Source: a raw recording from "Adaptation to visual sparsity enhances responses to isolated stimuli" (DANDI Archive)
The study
The authors use two-photon microscopy to image genetically targeted neurons of the motion-vision pathways in the optic lobe of living, head-fixed Drosophila viewing light and dark patterns. They ask how these neurons adapt to stimulus sparsity, that is, whether contrast changes are rare and isolated or dense. Neighbouring columns of the optic lobe serve neighbouring points of the visual field.

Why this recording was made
It is one of many, covering several cell types and flies. Here Mi1 neurons (medulla cells of the ON, or brightening, pathway) express GCaMP6f (brighter = more calcium) in a 2-7-day-old female (+;UASGC6f;R19F01). Top: fluorescence, background-subtracted. Bottom: difference from each pixel's median in this clip (grey none, white brighter, black dimmer). One plane; first minute of 7 min, 0 to 59.69 s, 195 frames about 0.31 s apart, each averaging 4 raw frames (stated 13 frames/s; the file also carries a conflicting rate of 3), so faster changes are blurred. Smoothed; fixed contrast. Which stimuli were shown, and when, is not recorded, nor is the scale. Speckle is photon noise; paired black and white edges may be tissue motion; faint stripes may be stray stimulus light. Bleaching was not corrected. The clip was not chosen for its content and may be uneventful.

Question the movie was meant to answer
Does calcium in Mi1 neurons change during the visual stimulation experiment, and if so where and when?

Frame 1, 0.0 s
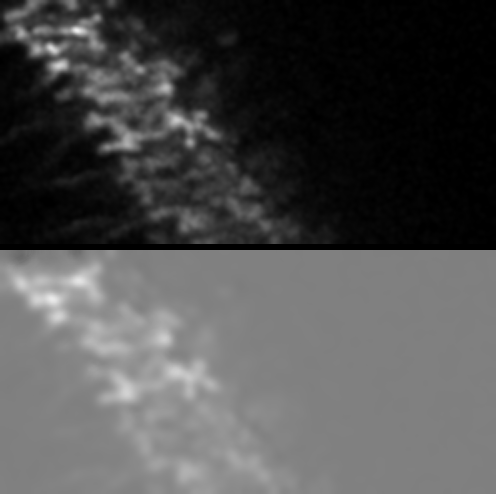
Mi1 neurons repeat once per medulla column, so neighbouring cells report neighbouring points of the fly's view. In other work, L1 lamina cells signal to Mi1 with glutamate, more when light falls and less when it rises, and this input is inhibitory, so Mi1 depolarises to brightening and passes a probably cholinergic ON signal to T4, the first direction-selective cells of this pathway (PMC6079023, PMC5435463). GABA also shapes this response, and Mi1 still responds when its own glutamate-gated channel GluClα is removed, so release from L1 inhibition is the simplest account rather than the whole one (PMC6845231). GCaMP6f follows the resulting calcium, and the study asks how these responses adjust when contrast changes are rare or dense.

This plane cuts a row of Mi1 arbors lying side by side as a band of knobby, branched tufts, with faint thin neurites leaving on one side only. That suggests one arbor layer, probably the deep output layer (M9-10) with its incoming axons, though the frame cannot exclude a more distal layer.

Calcium starts high: nearly every tuft is above its own clip median, most strongly in the columns at the upper end of the band and in two branched arbors midway; the dim neurites are raised less. A shared rise could reflect a luminance step, such as the screen or scanning laser switching on, or simply GCaMP6f not yet bleached. The unevenness probably means columns differ in drive or in indicator level.

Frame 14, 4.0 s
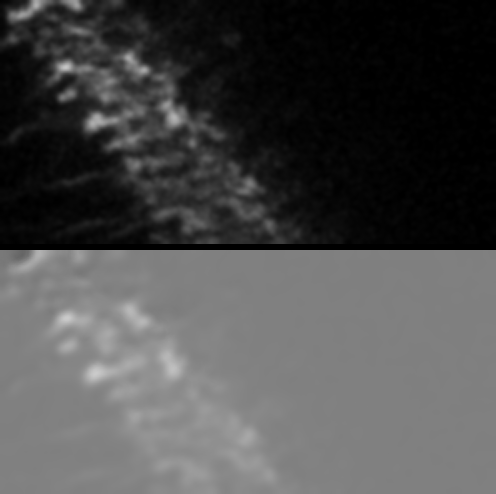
Mi1 columns share a slow rise and fall over these four seconds, with column-by-column differences on top. Nearly the whole row climbs to about 2.4 times its clip median by 0.3-0.6 s and then sags to about 1.5 times by 4.0 s. This fits a step of light followed by the fall to a lower plateau that Mi1 shows to sustained light in other work (PMC13211874); bleaching could add to the decline.

The local differences need another cause. The upper columns lose much of their signal by 1.8 s, while the paired tufts midway stay high or brighten further. Those two tufts are linked across the band and fluctuate together, so they are probably one column's arbor, perhaps a single Mi1, rather than two separate arbors as I first implied. At 4.0 s that pair has dropped while tufts just above it stand out. Local brightening at different points of the fly's view, releasing different Mi1 cells from L1 inhibition, could explain this, though stimulus timing is unknown. The paired bright and dark edge at the extreme upper end may be tissue motion, so I would not read it as calcium. Neurites are dim, but rise and sag in proportion to the arbors.

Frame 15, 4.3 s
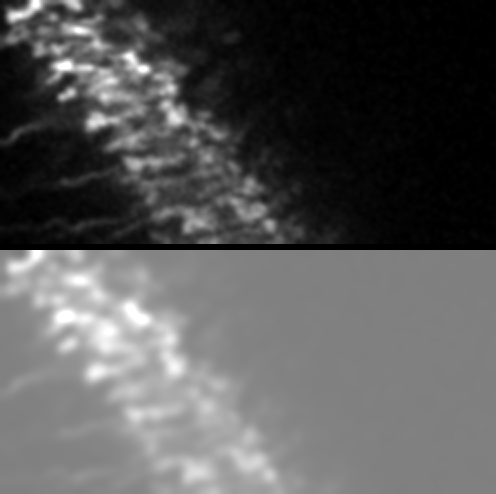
Mi1 calcium jumps across nearly the whole visible row of columns within one 0.3 s frame, with no detectable order along the row, unlike the changes before. The tufts standing out at 4.0 s rise further, and upper columns that had fallen recover strongly. The lower columns look weaker because they are dimmer at rest; relative to their own medians they reach about three times, as the upper ones do. Such a shared onset suggests that many points of the fly's view brightened together, probably relieving many Mi1 cells of L1 inhibition at once, through either a broad luminance step or a dense pattern.

The axon-like neurites roughly double as well, much as the arbors do in proportion, so calcium probably rises along the processes and not only in the arbors. The tufts keep their positions and the tissue-free background stays dark, which argues against sideways motion or stray screen light, although a small focus shift could contribute. Remaining unevenness between arbors could reflect local contrast, responsiveness or indicator level.

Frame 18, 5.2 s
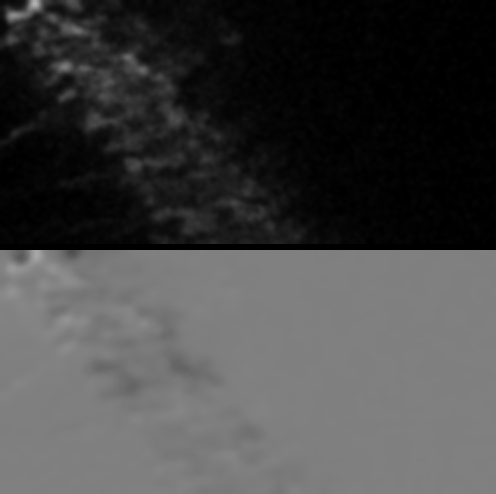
Mi1 calcium now falls across the whole row, so the shared rise was a brief transient lasting under a second. The fall begins modestly by 4.6 s and steepens by 4.9 s, and by 5.2 s most arbors are near or slightly below their clip medians. The neurites fade too, and the arbors keep their shapes and places as they dim, which makes a focus shift a weaker explanation.

The fall is not uniform: the midway columns dip below their medians by 4.9 s while upper columns are still above theirs. Light may have dropped across the view, letting L1 release glutamate and inhibit Mi1 again; or Mi1 may respond mainly to the change and adapt while light persists. The frames cannot separate these. GCaMP6f's own decay takes a few hundred milliseconds, so the underlying calcium probably fell faster. Dipping below the median need not mean inhibition below rest, because the median includes active periods.

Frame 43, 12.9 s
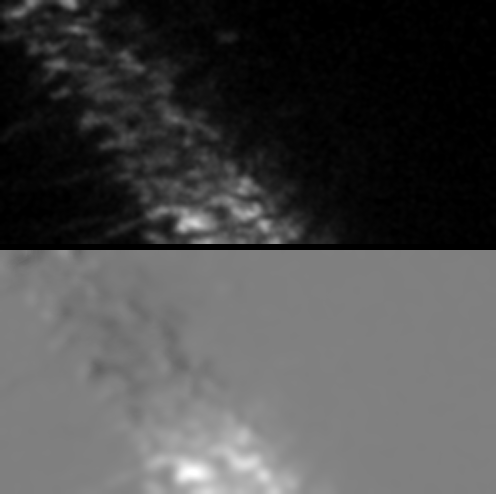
Mi1 cells show a second row-wide calcium rise, and this time it has an order along the row. After the row sinks to its lowest level at about 5.8-6.5 s, the upper columns are rising by 7.1 s and the lowest follow about 0.4 s later, so nearly every arbor is high at 7.7 s; the fall runs in roughly the same order. The simultaneous rise at 4.3 s fits a broad luminance step better, whereas a bright edge or region reaching the upper columns' part of the view first would explain this one. Most arbors are close to their medians by 9.2 s, except the extreme upper end, which stays high until about 10 s.

Modest, patchy activity follows: midway arbors stand out at 10.5 s, a lower group at 11.4 s, and columns above the midway ones at 11.7 s. By 12.9 s a contiguous group at the lower end is bright at about three times its median, while upper and midway columns lie below theirs. Light probably rose over the matching part of the fly's view, releasing just those columns from L1 inhibition; this could be a local patch or an edge arriving there. A neurite joining the active group brightens faintly. The upper arbors have shifted slightly, but motion would not brighten this whole group.

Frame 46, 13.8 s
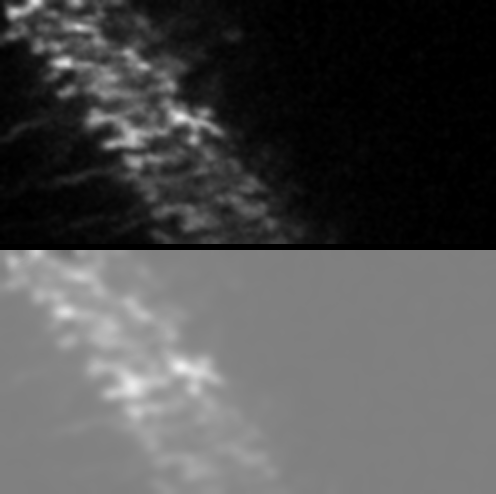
Mi1 calcium now sweeps along the row from the lower columns to the upper ones in about 0.6 s, the reverse of the order at 7.1-7.7 s. At 13.2 s the midway columns have joined the lower group at high calcium, while the extreme upper end is still near or below its median. By 13.5 s the upper columns peak as midway and lower ones fade, and by 13.8 s nearly all are falling. Neurites follow the same order, brightening first beside the lower and midway columns and then most strongly higher up, as expected if each serves the arbors beside it.

Because columns map the fly's view, a bright edge or bar crossing it probably released successive Mi1 cells from L1 inhibition; separate flashes in sequence could look similar. The lower response at 12.9 s was the start of this sweep. A fixed difference in speed or sensitivity between columns cannot produce both orders.

The midway pair stays highest at 13.8 s, suggesting slower decay or renewed local drive. The arbors hold their general layout, so motion cannot explain the sequence.

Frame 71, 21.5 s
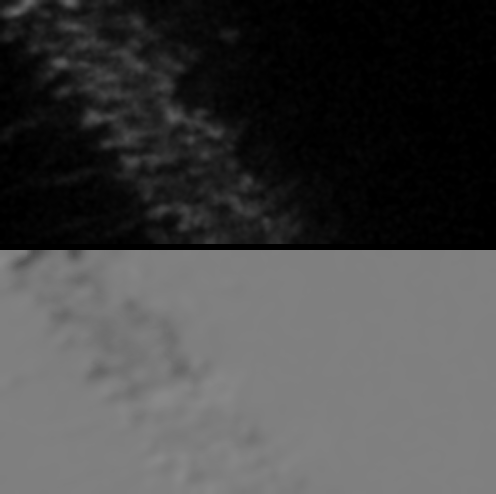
Mi1 calcium falls back after the sweep and stays low for several seconds, then rises across most of the row at 19.7-20.3 s, from the upper-middle columns toward the lower ones. By 15.1 s most arbors are slightly below their medians, and through 19.1 s they change only weakly, so these columns were probably seeing little brightening, or were held down by L1 or by adaptation.

At 19.7 s the upper and midway columns are up while the lowest are not; by 20.0 s the midway and lower columns peak at two to nearly three times their medians, and the upper ones are already fading. The extreme upper end hardly takes part. The lag along the row is about 0.3 s, in the direction seen at 7.1-7.7 s, so a bright edge crossing the view that way is a good explanation, though its path or extent probably differed, since the response is weaker and does not begin at the top. By 20.6 s little remains, and at 21.5 s nearly all columns are near or below their medians.

The midway pair is among the strongest at 19.7-20.3 s. Its large rises and dips now suggest high indicator level or strong responsiveness more than slow decay. The arbors have shifted slightly at 21.5 s, so I would not interpret the finer edges.

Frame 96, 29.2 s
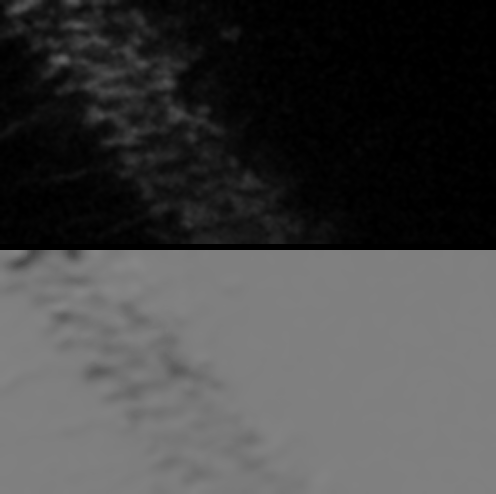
Mi1 calcium shows local responses that separate neighbouring columns, then another lower-to-upper sweep. From 22.8 s a few midway arbors rise modestly. A lower column, brightest at its far-side tuft, doubles at 23.4 s and again at 24.6 s. At 24.0 s activity is concentrated in a branched arbor on the far side of the band and a strand level with it on the neurite side, just below the midway tufts that dominate at 25.2 s. These are probably two adjacent Mi1 cells, each spanning the band, so what I called one midway pair may at times have mixed both; I keep the name for the upper of the two.

The lower columns rise from 25.1 s, the midway and lower ones are high at 25.5 s, and at 25.8 s the upper columns peak at about 2.5 times their medians as the lower ones fade. The sweep takes about 0.6 s, as at 12.8-13.4 s and in the same direction, so a bright edge or bar probably crossed the view that way again. By 26.8 s nearly all are near or below their medians.

At 28.6 s one band-spanning arbor above the midway pair flashes alone for about one frame, and the row is quiet at 29.2 s, probably from weak ON drive or adaptation; bleaching cannot explain it, since the row was lower still at 6 s.

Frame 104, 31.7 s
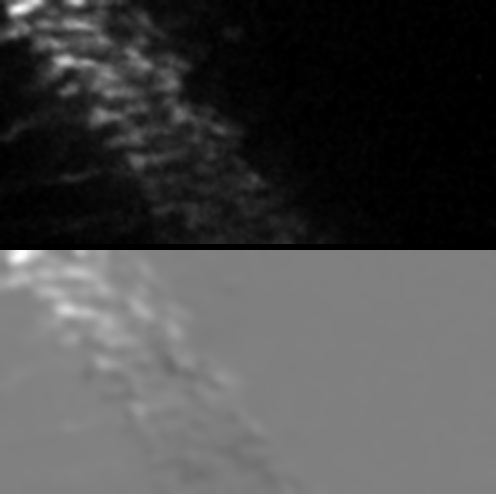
Mi1 calcium now isolates what is probably a single column. Between 29.5 and 30.2 s one branched arbor just above the midway pair brightens across the full width of the band, while its immediate neighbours stay at or below their medians. It peaks at 30.5 s, is fading by 30.8 s and is back down by 31.4 s. Its linked branches rise and fall together, supporting the idea that one Mi1 cell spans the band. A small, isolated brightening in the fly's view would explain this; a smaller rise in a lower arbor and its neurite over the same period could reflect a second spot.

At 31.7 s the upper columns jump together within 0.3 s, the midway ones rise weakly and the lowest barely respond. Light probably rose over a wider patch, or an edge has just entered there. The recently active arbor joins but stays below its earlier peak, perhaps from weaker drive or adaptation. Slight tissue motion blurs the lower edges but cannot explain the upper rise.

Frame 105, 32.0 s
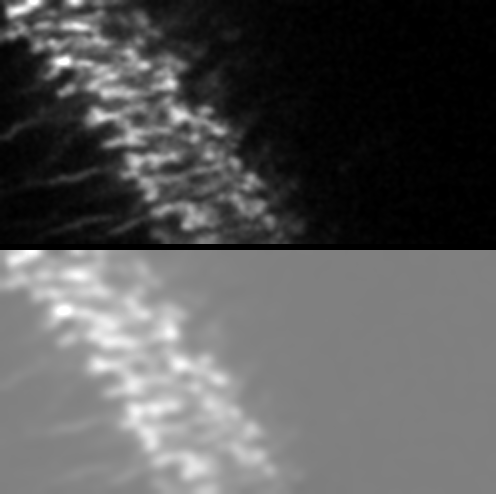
Mi1 calcium now rises along nearly the whole row, so the jump in the upper columns at 31.7 s was the leading part of a wider response rather than a separate patch. Within 0.3 s the midway and lower arbors go from near their medians to about three times them, while the upper ones hold or climb further. Neurites beside the midway and lower columns brighten with them, including two that were barely visible before.

This order, upper first with a lag of about 0.3 s, matches 7.1-7.7 and 19.7-20.0 s and is opposite to the sweeps at 13.2 and 25.5 s. Row-wide responses have thus come about every 6 s since 7 s, with alternating order. Fixed latency differences between columns cannot reverse, so bright edges crossing the fly's view in alternating directions are the better explanation. Because the upper columns do not fade as the lower ones rise, a broad bright region fits here better than a narrow bar. The lower arbors also look sharper now, so some motion or focus change may contribute, but not explain so large a rise.

The arbor active at 30.5 s is bright again, so any adaptation there was incomplete.

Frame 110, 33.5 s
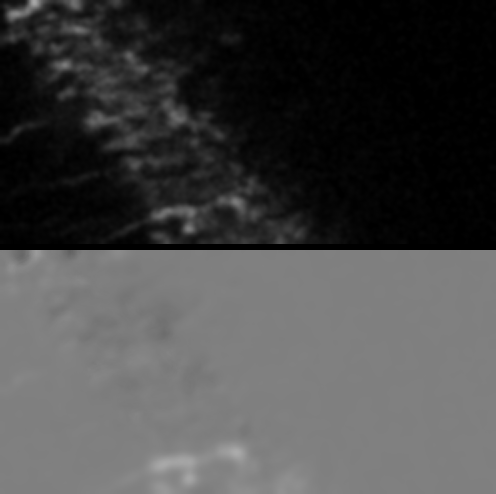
Mi1 calcium now drains from most of the row over about a second, leaving what is probably one lower cell active. The fall begins by 32.3 s and is clear by 32.6 s in many upper and midway columns, while the lowest arbors stay high. By 32.9 s a patch just above the midway pair also lingers, so the fall does not follow a clean upper-to-lower order, and a single passing edge explains it poorly.

At 33.2 s one lower arbor stands out, continuous with its neurite and apparently linked across the band. This is the clearest evidence so far that a neurite feeds a single band-spanning Mi1 arbor. It held its signal while neighbours with the same indicator dropped, so prolonged or renewed local brightening is likelier than slow GCaMP6f decay, though weaker adaptation or high calcium buffering could contribute.

By 33.5 s this cell is fading too and most columns are near or slightly below their medians. Paired edges at the extreme upper end may be motion.

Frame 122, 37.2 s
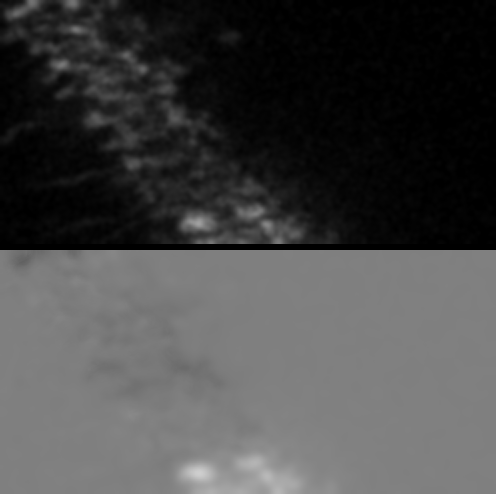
Mi1 cells respond a few columns at a time, in an order that jumps along the row, before the lowest columns rise together. As the lower cell fades, one branched midway arbor starts rising at 34.2 s and peaks at 34.5 s across the full width of the band, at about 2.7 times its median; it is probably the far-side arbor and strand that were active at 24.0 s. By 35.4 s it is back down and upper columns rise modestly. At 36.0 s a second band-spanning arbor higher up, probably the one that flashed at 28.6 and 30.5 s, brightens weakly; at 36.6 s the row is nearly quiet.

Each response rises and falls within about a second, and the irregular order argues against a single moving edge. Small, scattered brightenings in the fly's view, each releasing one or a few Mi1 cells from L1 inhibition, are likelier, though spontaneous activity is not excluded. Neighbours show no consistent added dip as the midway arbor peaks, so this gives no clear sign of the surround inhibition proposed for medulla cells in other work (PMC13211874).

At 37.2 s the lowest columns light up strongly, the group that led at 12.9 and 25.1 s, and on the six-second beat of the row-wide responses, so another sweep may be beginning. The branch that led at 33.5 s is comparatively weak.

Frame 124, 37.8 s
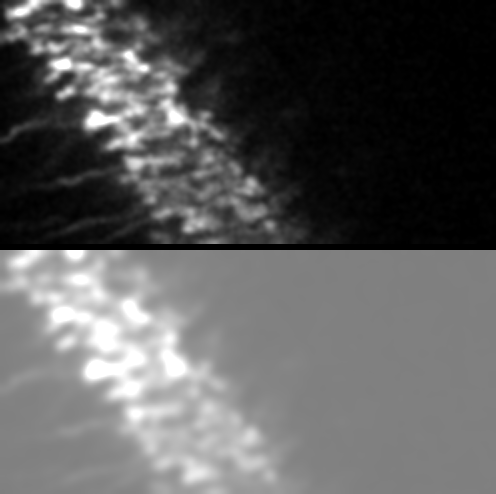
Mi1 calcium sweeps along the row again, from the lower columns to the upper ones, in about half a second. By 37.5 s the midway columns have joined the lower group while the extreme upper end is still at or below its median; by 37.8 s the upper columns are strongly active and the lower ones are partly fading. Neurites follow: those beside the lower arbors are brightest at 37.5 s, and the uppermost visible one rises clearly only at 37.8 s. The lower response at 37.2 s was the start of this sweep.

The order matches 12.9-13.8 and 25.1-25.8 s, so a bright edge or bar probably crossed the fly's view the same way, releasing successive Mi1 cells from L1 inhibition. The fading behind the front could reflect renewed darkening or transient Mi1 responses.

Sweeps this way now recur about every 12 s, alternating with upper-first rises at 7.4, 19.8 and 31.9 s. In strength and detail this one resembles 13.2 s, about 24 s earlier, more than the weaker one between them, so the stimulus probably runs through several versions before repeating.

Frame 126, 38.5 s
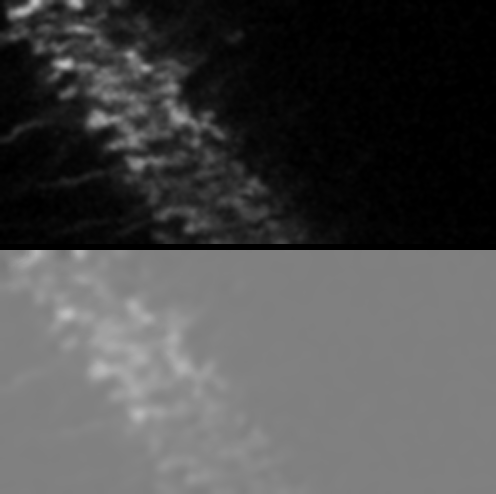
Mi1 calcium drains from the whole row after the sweep, and no new group of columns takes over. Between 37.8 and 38.2 s the upper and midway arbors lose much of their signal together, and by 38.5 s most are only modestly above their medians. The lower columns, which led the sweep, are closest to baseline; the midway pair and a few arbors above it keep the most residue. Neurites dim as well, and the arbors hold their shapes, so focus change is a poor explanation.

The fall only partly retraces the sweep: upper columns rose late but fade at least as early as midway ones. A narrow bar leaving in strict order would not readily predict this. Light may have dropped broadly, restoring L1 inhibition, or each Mi1 response may be intrinsically brief. The decline takes a few hundred milliseconds, near GCaMP6f's own decay, so the drive probably ended close to 37.8 s, and some remaining signal may be indicator lag.

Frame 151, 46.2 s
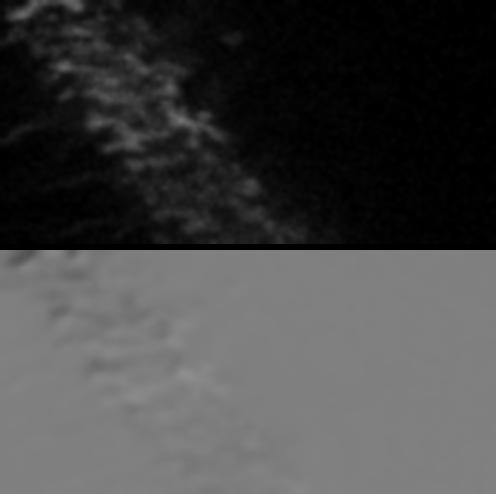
Mi1 cells pass from local responses to another row-wide rise at 44.0-44.6 s, running from upper to lower columns. The midway pair and then the arbor above it linger at 39.1-39.4 s, and by 39.7 s most arbors are near their medians. At 40.9 s the extreme upper end is bright and the lowest columns rise slightly. Columns above the midway pair respond across the band from 41.2 to 42.5 s, and at 43.1 s one lower column, the one active at 23.4 s, more than doubles while its surroundings stay flat. This irregular order fits separate small brightenings in the fly's view better than a moving edge, though spontaneous activity is possible.

The upper columns then jump at 44.0 s, midway and lower ones peak at 44.3 s at over three times their medians, and the lowest are highest at 44.6 s as the upper ones return to baseline. The signal therefore crosses the row in about 0.4 s, rising and falling in the same order, as a bright edge or bar travelling that way would produce. It keeps the six-second beat and closely resembles the rise at 20.0 s, 24.3 s earlier, which supports a stimulus cycle of about 24 s.

At 45.5 s the branched far-side arbor and the strand level with it brighten together, as at 24.0 and 34.5 s, which strengthens the case for one band-spanning Mi1 cell. The row is quiet at 46.2 s.

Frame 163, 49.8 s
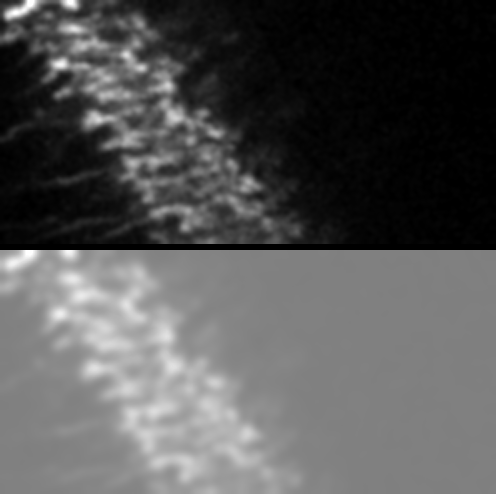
Mi1 cells go from scattered, cell-by-cell responses to another strong row-wide calcium rise. At 46.8 s both tufts of the midway pair brighten together while the adjacent far-side arbor does not, which supports the pair being one band-spanning Mi1; the fall around it had begun earlier and continues afterwards, so it need not be inhibition by the active cell. Weak lower activity follows at 47.4-47.7 s, then upper columns at 48.0 s. At 48.6 s a tuft below the pair and the neurite joining it light up together, while the lowest columns dip. Small brightenings at separate points of the fly's view fit this irregular order better than one moving edge.

Between 49.2 and 49.8 s nearly every arbor rises, including those just active, and neurites follow. The lowest columns lead slightly and the extreme upper end is last, by about 0.4 s, though columns between them rise almost together. A bright edge or broad bright region probably released most Mi1 cells from L1 inhibition in quick succession. Bleaching and adaptation have therefore not abolished responsiveness. The rise keeps the six-second beat and comes 24 s after the lower-first sweep at 25.5 s, which it partly resembles.

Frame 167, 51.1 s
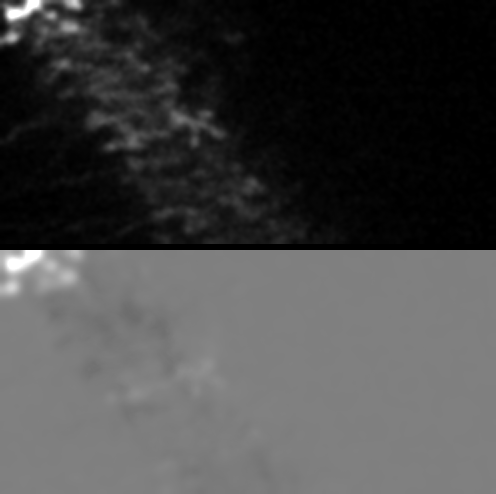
Mi1 calcium drains from the lower columns first and the upper ones about half a second later, so the shared rise ends in the lower-to-upper order of the earlier sweeps. By 50.2 s the lower arbors and their neurites have lost much of their signal, while upper columns hold or climb further and the neurite beside them stays bright. Upper columns fall by 50.5 s, and most of the row is near its medians at 50.8 s. The response at 25.5-26.2 s, 24 s earlier, ended in the same order. A broad bright bar, or a bright region trailed by a dark edge, could restore L1 inhibition column by column; differing adaptation could also contribute.

By 51.1 s many upper arbors dip below their medians, yet the branched far-side arbor and its neurite-side strand stay slightly high together, another joint response that favours one band-spanning Mi1. The extreme upper end peaks last, at 50.2 s, and stays at about twice its median. The arbors barely move sideways here, so sustained calcium is the likelier cause, although a change of focus is not excluded.

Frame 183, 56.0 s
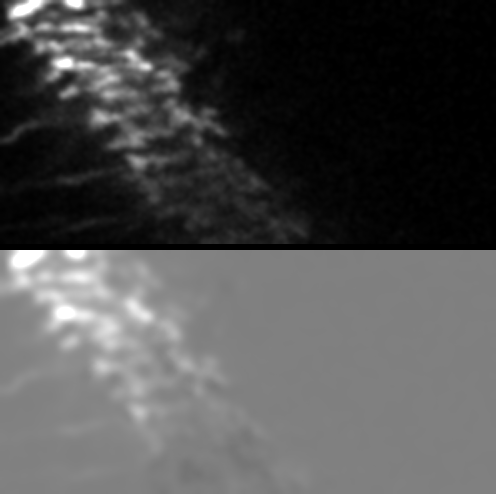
Mi1 cells pass through a quiet few seconds, then respond strongly in the upper and midway columns while the lowest stay at or below their medians. The extreme upper end loses its signal by 52.6 s. One lower column brightens at 51.7 s, the lowest ones rise modestly at 52.0-52.3 s, and the branched far-side arbor and its strand stay slightly high together through 52.6 s. By 53.5-54.5 s nearly all are near or below their medians.

A weak rise above the midway pair at 55.1 s precedes the strong response at 56.0 s, with neurites brightening too. Light probably rose over part of the fly's view, or an edge has just entered it from that side, releasing those Mi1 cells from L1 inhibition; the lower columns' gap is unlikely to be bleaching, since they responded at 49.8 s.

The pattern closely resembles 31.7 s, 24.3 s earlier, and falls on the six-second beat of the row-wide responses. The weak local responses of the preceding seconds show no such match.

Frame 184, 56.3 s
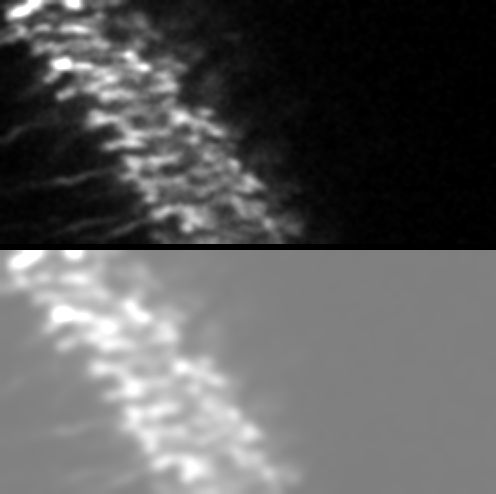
Mi1 calcium now spreads to the lower columns, so within 0.3 s the response at 56.0 s becomes row-wide. The lower arbors go from near or below their medians to three or four times them, while upper and midway columns hold or climb further. A neurite beside the lowest arbors becomes visible, running into a branched arbor that lights up with it. The lower columns were therefore not left out, only later, by about 0.35 s.

The same upper-then-lower order appeared at 31.7-32.0 s, 24.3 s earlier, and the 7.4-7.7 s rise precedes that by the same interval. Between them come lower-first sweeps and weaker rises on a beat of about 6 s, so this strengthens the case for a stimulus cycle of four steps. A bright edge or region reaching the upper columns first fits best; a shared brightening to which they always respond sooner does not, because the order reverses in the lower-first sweeps. The uppermost visible neurite dims meanwhile, perhaps slipping out of plane, as the arbors shift slightly; motion cannot explain so broad a rise.

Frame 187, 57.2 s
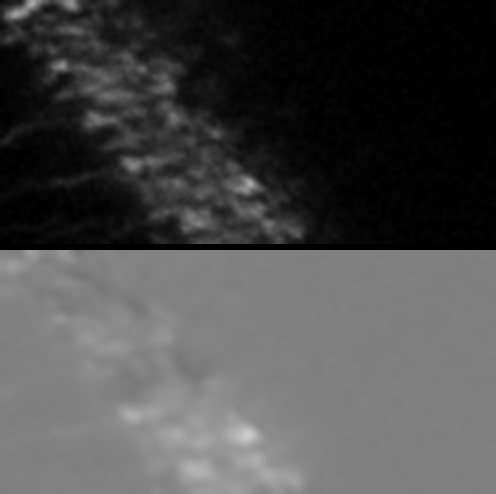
Mi1 calcium drains from most of the row within about a second, but two sets of arbors break from the general fall. By 56.6 s many midway columns have dropped sharply, while a group above them holds or climbs further across the width of the band, most clearly at its far-side tuft; this includes the arbor that was active alone at 30.5 s. That group fades by 56.9 s and is near its medians by 57.2 s. Meanwhile a lower far-side tuft brightens at 56.9 s and remains the strongest residue, alongside a neurite-side tuft whose neurite stays faintly visible; the far-side tuft belongs to the lower column active at 23.4 and 43.1 s.

Such local rises amid falling neighbours cannot be GCaMP6f lag alone. Small bright patches probably kept or renewed relief from L1 inhibition there, though cells could also differ in adaptation. As after the 32.0 s rise, the upper columns fall first and the lower ones last, so the broad course repeats. The cell left brightest does not: at 33.2 s it was a different arbor, closer to the lower end.

